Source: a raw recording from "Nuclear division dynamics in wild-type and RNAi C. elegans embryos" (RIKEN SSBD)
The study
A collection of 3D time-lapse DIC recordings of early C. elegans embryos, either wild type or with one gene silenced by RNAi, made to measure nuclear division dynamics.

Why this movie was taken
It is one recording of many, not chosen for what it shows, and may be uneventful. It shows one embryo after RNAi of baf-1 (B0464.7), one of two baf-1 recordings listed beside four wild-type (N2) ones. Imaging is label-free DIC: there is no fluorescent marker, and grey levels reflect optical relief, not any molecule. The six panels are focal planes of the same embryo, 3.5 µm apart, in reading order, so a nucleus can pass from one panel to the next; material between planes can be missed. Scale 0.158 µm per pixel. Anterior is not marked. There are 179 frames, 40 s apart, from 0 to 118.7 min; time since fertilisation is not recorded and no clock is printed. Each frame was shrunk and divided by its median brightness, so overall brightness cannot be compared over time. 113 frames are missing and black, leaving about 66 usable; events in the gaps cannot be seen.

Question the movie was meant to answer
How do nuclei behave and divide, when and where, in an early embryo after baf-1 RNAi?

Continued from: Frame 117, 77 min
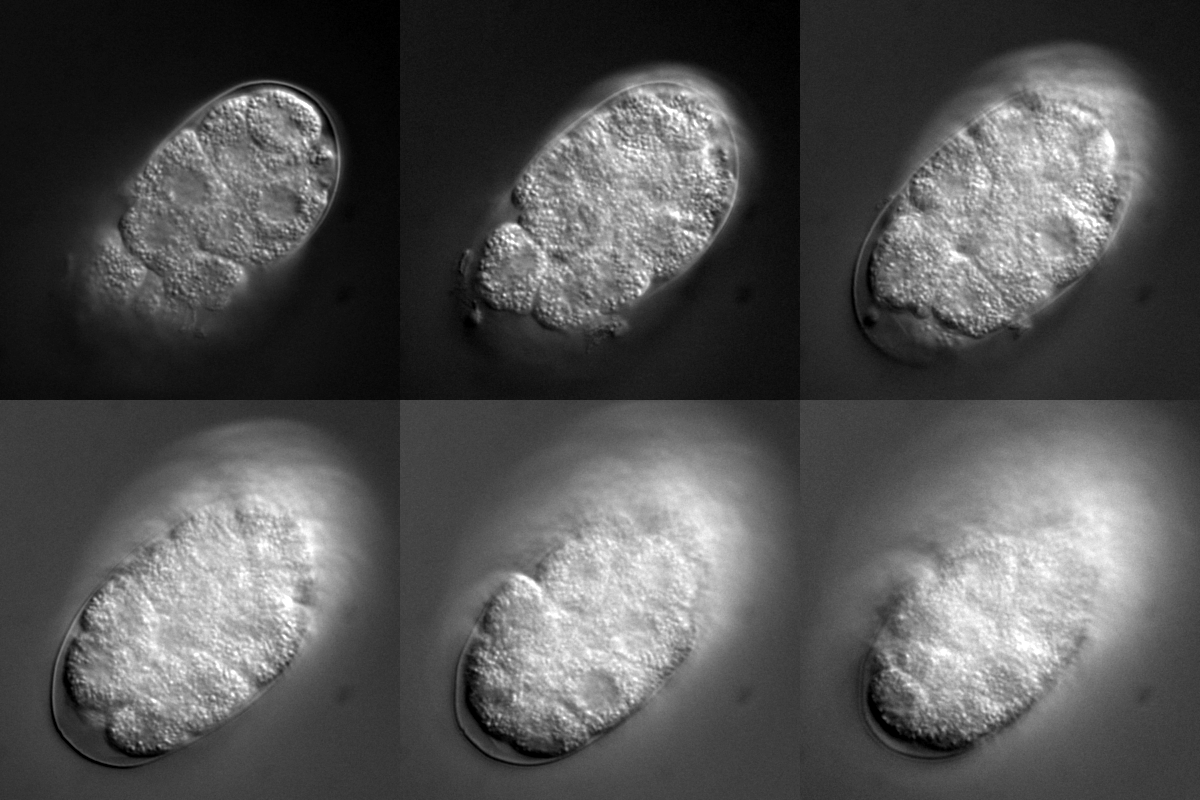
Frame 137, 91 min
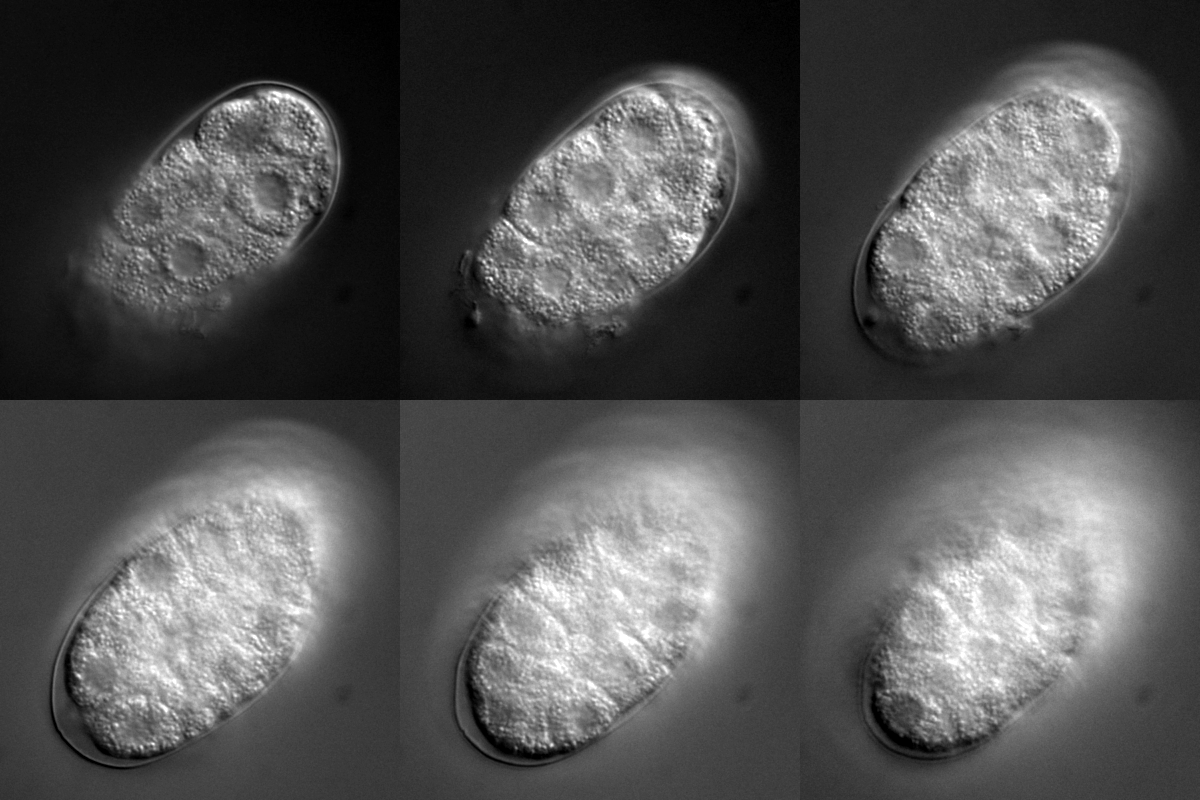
The newly divided AB cells have completed nuclear re-formation and spent most of this interval in interphase, supporting the mitosis inferred at 77 min. By 79 min a small round nucleus already sits in the anterior cell in the second plane that was hazy before. By 82 min about six nuclei are distinct in the shallowest plane alone, and the anterior lobes have pressed together as their clefts close. Several nuclei are larger by 91 min, with round clearings visible into the deepest planes.

Some posterior cells are now changing. Of two distinct shallow nuclei near that pole at 82 min, only a broad haze remains, and its cell has domed beside a cleft; this fits mitotic entry, or a deeper nucleus. A nucleus in C's former territory has moved from the first plane to the second.

The two presumed E daughters behave differently: both keep sharp nuclei throughout, and the one on the ventral flank has drifted only 1-2 µm inward. Wild-type E daughters have an unusually long cycle, about 42 minutes, and are the first cells to ingress (PMC4152275); the first feature fits, while inward movement has barely begun.

The resolved nuclei are round and single, so gross envelope re-formation still works after baf-1 RNAi.

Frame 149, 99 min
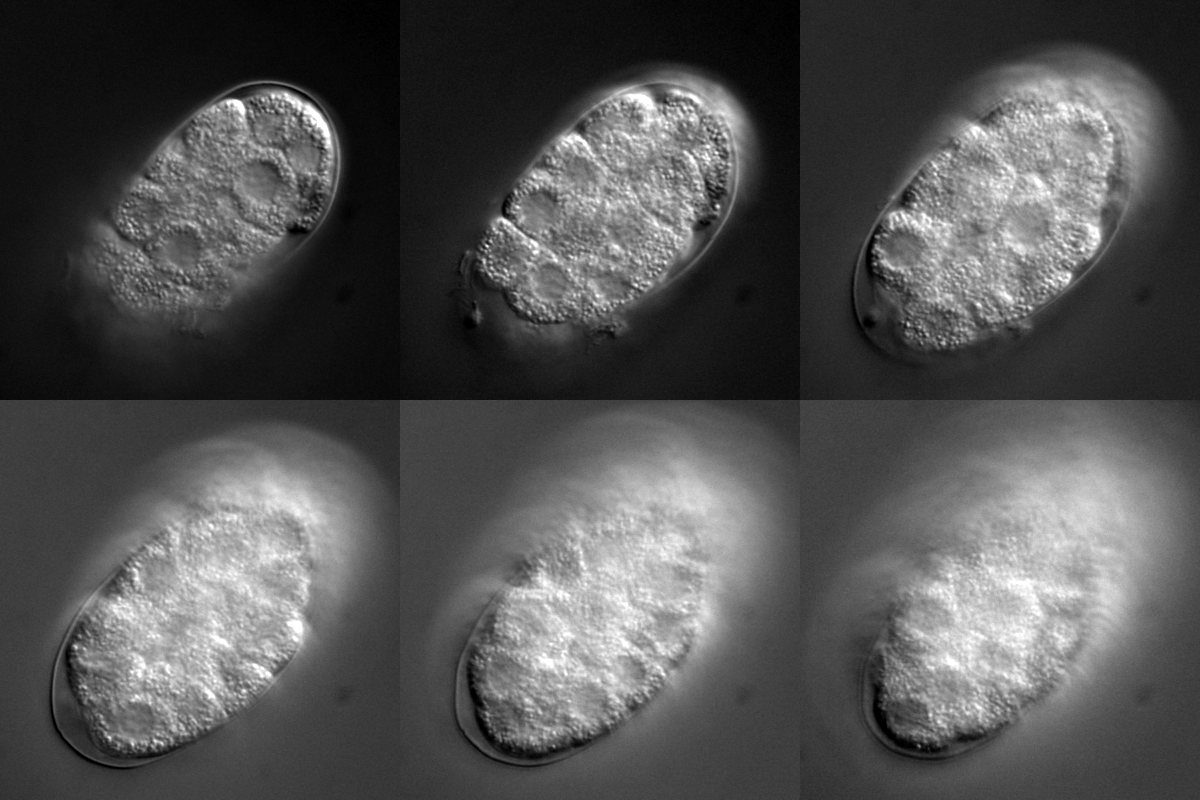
The anterior AB cells are rounding up around large nuclei, probably late in interphase or prophase before the next AB mitosis. In the third plane, the cell near the anterior pole, broadly joined to its neighbours at 91 min, is a dome set off by a deep cleft by 97 min, and its nucleus remains sharp. Rising cortical tension probably drives this. Neighbouring AB cells in the second plane also bulge, but no furrow or nuclear loss is clear. About 22 minutes after the last AB round, this fits the lengthening cycles of normal development.

At the posterior pole, the hazy, domed cell has probably divided: between 92 and 97 min a new notch cuts its former territory, leaving a smaller cell.

The presumed E daughter on the ventral flank is now leaving the surface. Its nucleus stays in the third plane but has moved about 3 µm inward since 91 min, and small rounded cells have appeared between it and the shell. In other work endodermal precursors internalise by myosin-driven apical constriction (PMC10081768), so this is probably early gastrulation, although identity rests on position and timing. The nucleus lost from the second plane after 92 min is a different one that was already turning hazy. Resolved nuclei remain single and smooth despite baf-1 RNAi.

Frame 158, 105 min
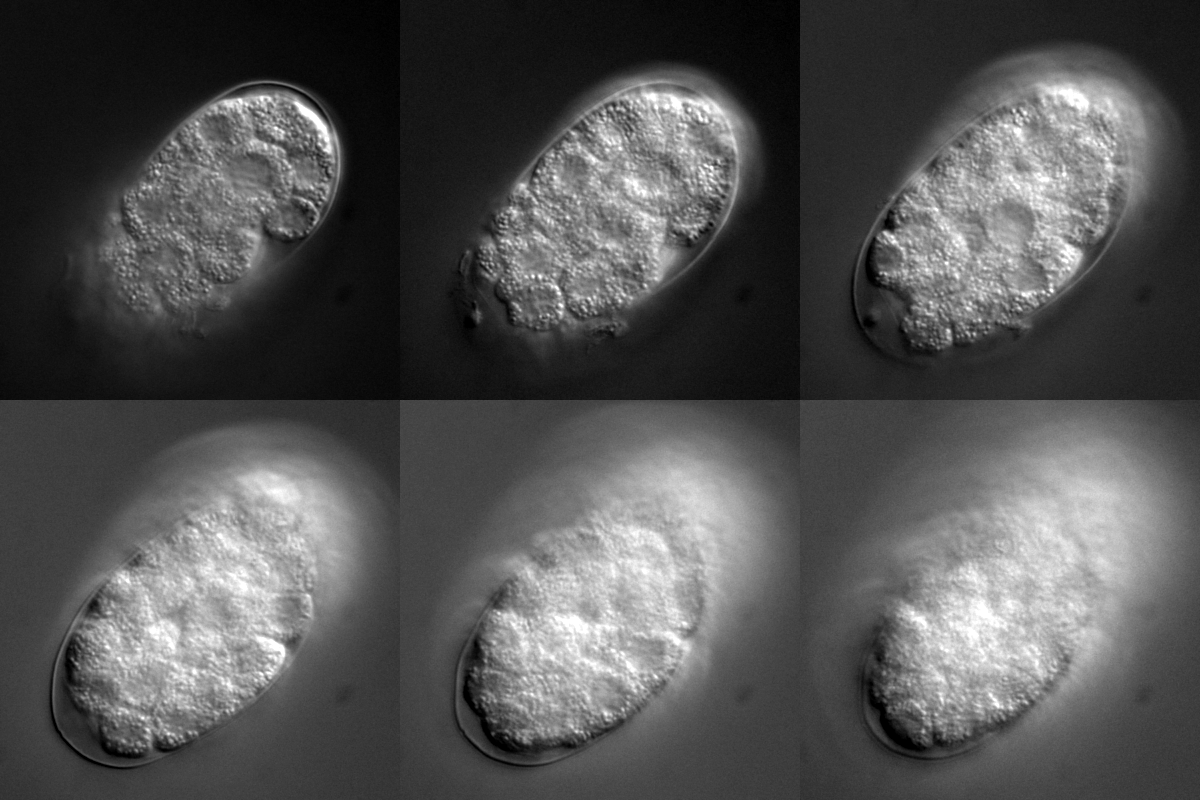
The AB lineage has probably gone through its next near-synchronous mitosis, heading toward thirty-two AB cells, which supports the earlier reading of late interphase or prophase. In the third plane, the domed cell near the anterior pole has a sharp nucleus at 99 min and a softer one at 100. By 101 min that nucleus has become an ill-defined clearing and the cell is broader and wedge-shaped, fitting envelope breakdown and spindle assembly. By 105 min smaller rounded lobes occupy its place, one with a small clearing that may be a young nucleus. Neighbours in the second plane also lose their nuclei and are cut by new clefts; cytokinesis itself falls after 101 min.

Both presumed E daughters keep large nuclei while the AB cells divide, so their cycle runs on a separate clock. Both are also moving away from the ventral surface. The nucleus in the third plane has gone a further 2 µm or so inward and small cells now lie outside it. The shallow one near the posterior pole has moved about 6 µm inward since 77 min, with a deep cleft and a small rounded cell beside it. Paired inward movement strengthens the reading of endoderm ingression. The shallow nucleus is now elongated and softer-edged, perhaps nearing mitosis.

The AB daughters are too young to judge for baf-1 defects.

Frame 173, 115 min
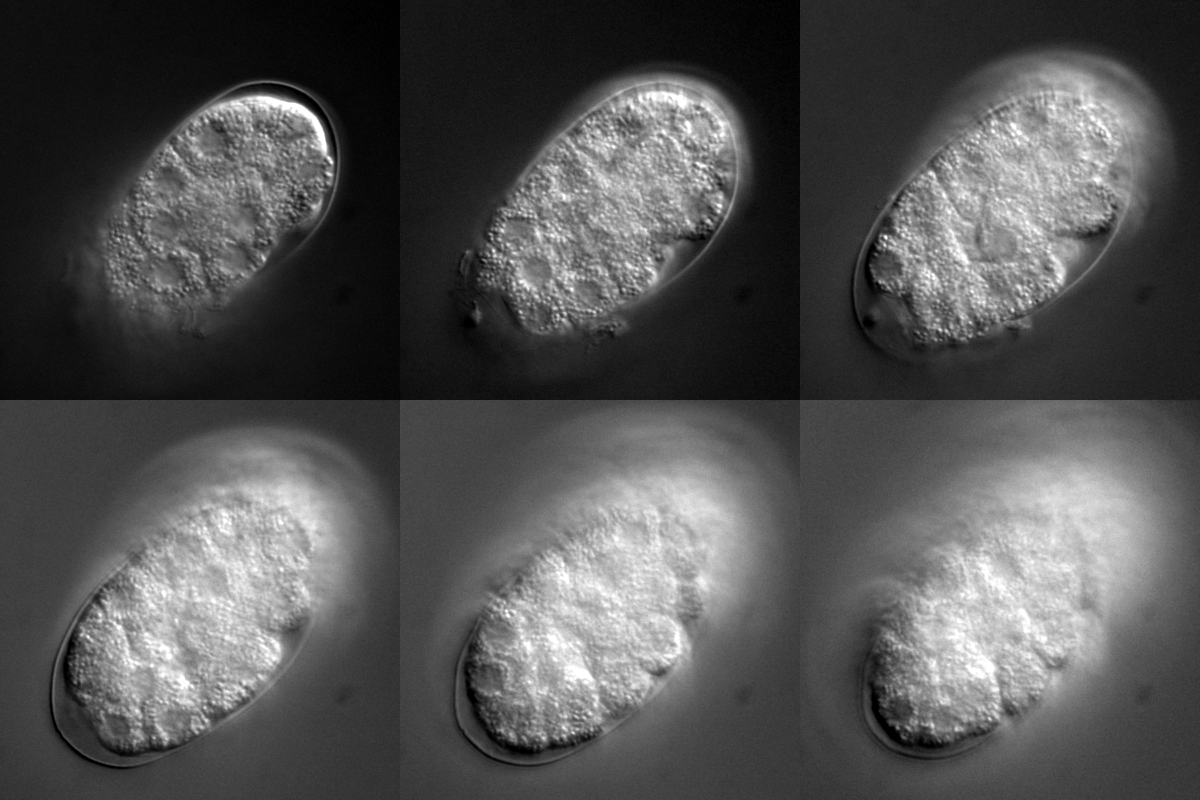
The AB daughters have now returned to interphase, supporting the mitosis inferred at 105 min. The second plane, then mostly clefted lobes with hazy interiors, holds a large round nucleus near the anterior flank and a fainter one beside it, and several soft round clearings appear in the first plane. In the upper three planes many lobes have flattened together as their notches close, probably as cortical tension falls and adhesion recovers. Deeper anterior cells instead bulge beside sharper clefts, perhaps moving or rounding.

The presumed E daughter in the third plane now lies near the embryo's centre, outlined by long, converging boundaries, and its nucleus is still distinct. The wedge shape and internal position fit a cell that has ingressed, although crowding by neighbours may add to the shape. Further movement is mainly toward the anterior.

Its shallower partner divides first. By 107 min only a pale outline remains where its nucleus was, and by 111 min a smaller nucleus lies there, so mitosis is probable although no furrow is seen. That is about 41 minutes after E divided, close to the 42 minutes of wild-type E daughters (PMC4152275). Resolved AB nuclei look single and rounded, so gross nuclear re-formation again survives baf-1 RNAi.

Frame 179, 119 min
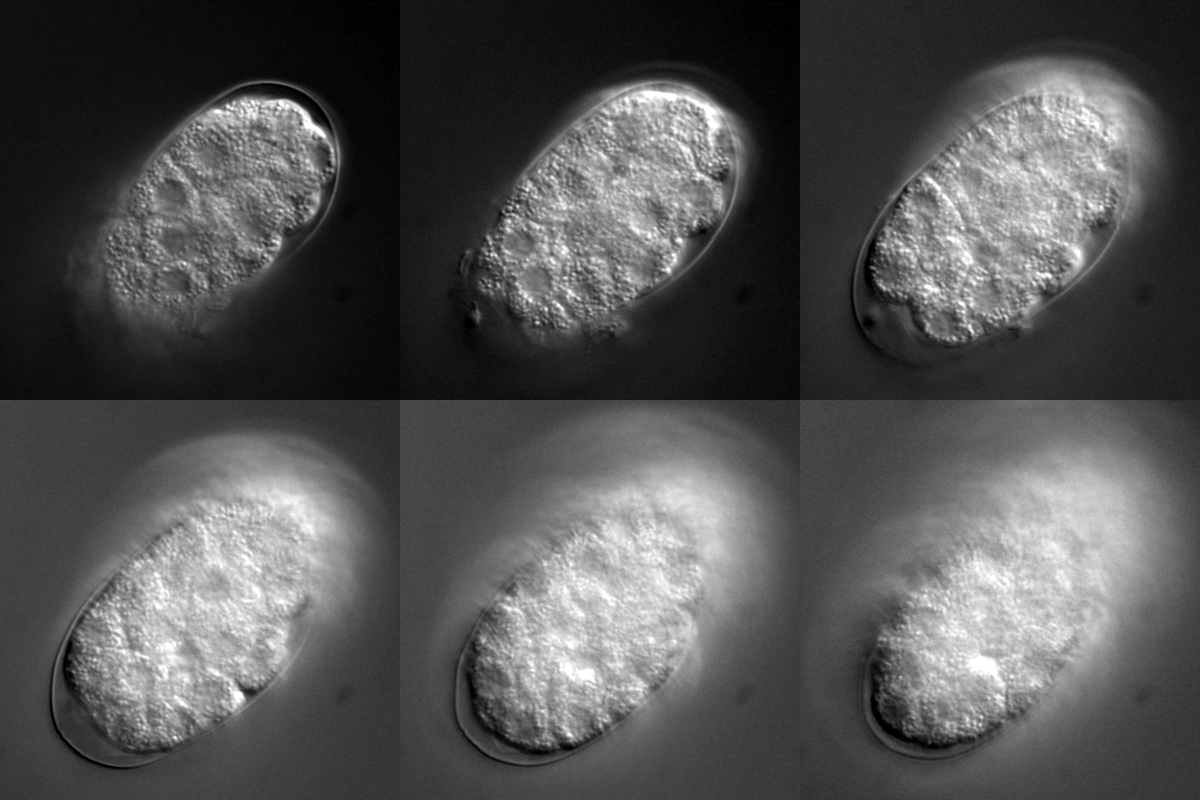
The central cell, the later of the two presumed E daughters, enters mitosis. Its nucleus is distinct in the third plane at 115 min, softens within a minute and is gone by 117, leaving a broad haze with no clear edge. This speed favours envelope breakdown rather than drift out of focus, and no matching nucleus appears at that site in the planes above or below. It comes about 50 minutes after E divided and some 10 minutes after its partner, a larger gap than expected for wild-type E daughters, which usually divide close together. No furrow is seen.

At the posterior pole, new notches cut the upper planes by 117 min and lengthen into curved boundaries around rounded cells by 119, probably cytokinesis or mitotic rounding.

The anterior AB cells remain in interphase. One on the flank gains a smooth curved border and a rounded nucleus in the third plane, and a neighbour bulges into the anterior space around its own nucleus.

The recording ends with most resolved nuclei single and rounded and lineages still staggered. Gross nuclear re-formation survived this baf-1 RNAi; knockdown may have been weak, and bridges or micronuclei would escape DIC.

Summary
The embryo divides by coupling a nuclear cycle of envelope breakdown and re-formation to actomyosin cleavage, with each lineage keeping its own timing. At 0 min the zygote was in pseudocleavage. The furrow relaxed and the pronuclei met by 5 min. Their envelopes had broken down by 9 min, and cytokinesis separated AB from P1 at 13–15 min. Both cells re-formed a main nucleus, and by 36 min a diamond of four cells had formed. The AB lineage and then probably EMS divided at 39–47 min, before P2 furrowed at about 50 min. Later AB rounds came at about 57–59 min (cleavage seen), 74–77 and 101–105 min. MS and E divided together at about 65–67 min, then C. Around each AB round, cells tended to round up and open clefts, then flatten together as nuclei regrew, probably as cortical tension rose and fell. From about 91 min the two presumed E daughters moved inward from the ventral surface, probably beginning gastrulation. Cell names are inferred from position and timing.

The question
Partly answered. Nuclei migrated, broke down and re-formed through the zygotic division and about five AB-lineage rounds. Order looked normal: AB before P1, AB daughters and probably EMS before P2, then E and MS after the next AB round. The last two AB intervals were about 17 and 26 minutes; in one wild-type recording of the same set they were about 17 and roughly 25. The two rounds before 58 min took about 32 minutes against 27, but temperature and the gaps leave this open. Resolved nuclei were round and single, without obvious fragments, and those of the other baf-1 recording also looked round to the four-cell stage. Strong BAF-1 depletion makes all pronuclei multi-lobed (PMC10668030), so depletion here was probably partial. Label-free DIC cannot show chromatin bridges, small micronuclei or leaky envelopes. With knockdown unmeasured, this neither shows a baf-1 defect nor excludes a fine one.

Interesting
1. AB's nucleus began as ill-defined patches against the new boundary at 15 min and was round by 19; P3's irregular patches at 54 min had rounded by 66–71. Wild-type AB nuclei in the same dataset also start beside the boundary, so at least the AB case needs no baf-1 explanation. A slight delay remains possible. Low confidence. Test: histone and lamin or nuclear-pore reporters, N2 versus RNAi, with knockdown measured.

2. Clefts opened around AB divisions (77, 105 min) and closed in interphase (91, 115 min). Cell-cycle control of cortical tension and adhesion may set how tightly the embryo packs. The rhythm is moderately certain, its cause less so. Test: image NMY-2 and HMR-1 with a cell-cycle marker, then lower myosin activity.

3. One presumed E daughter kept a sharp nucleus from 71 to 115 min and moved about 7–8 µm inward from the ventral flank; its partner moved about 6 µm and lost its nucleus by 107 min. The long cycles (about 41 and 50 min) and paired inward movement fit Ea and Ep ingressing, with 42-minute cycles in wild type (PMC4152275). The movement is clear, identity fairly likely, and the 10-minute asynchrony unexplained. Test: lineage tracing with an end-1 or end-3 reporter and a membrane marker.

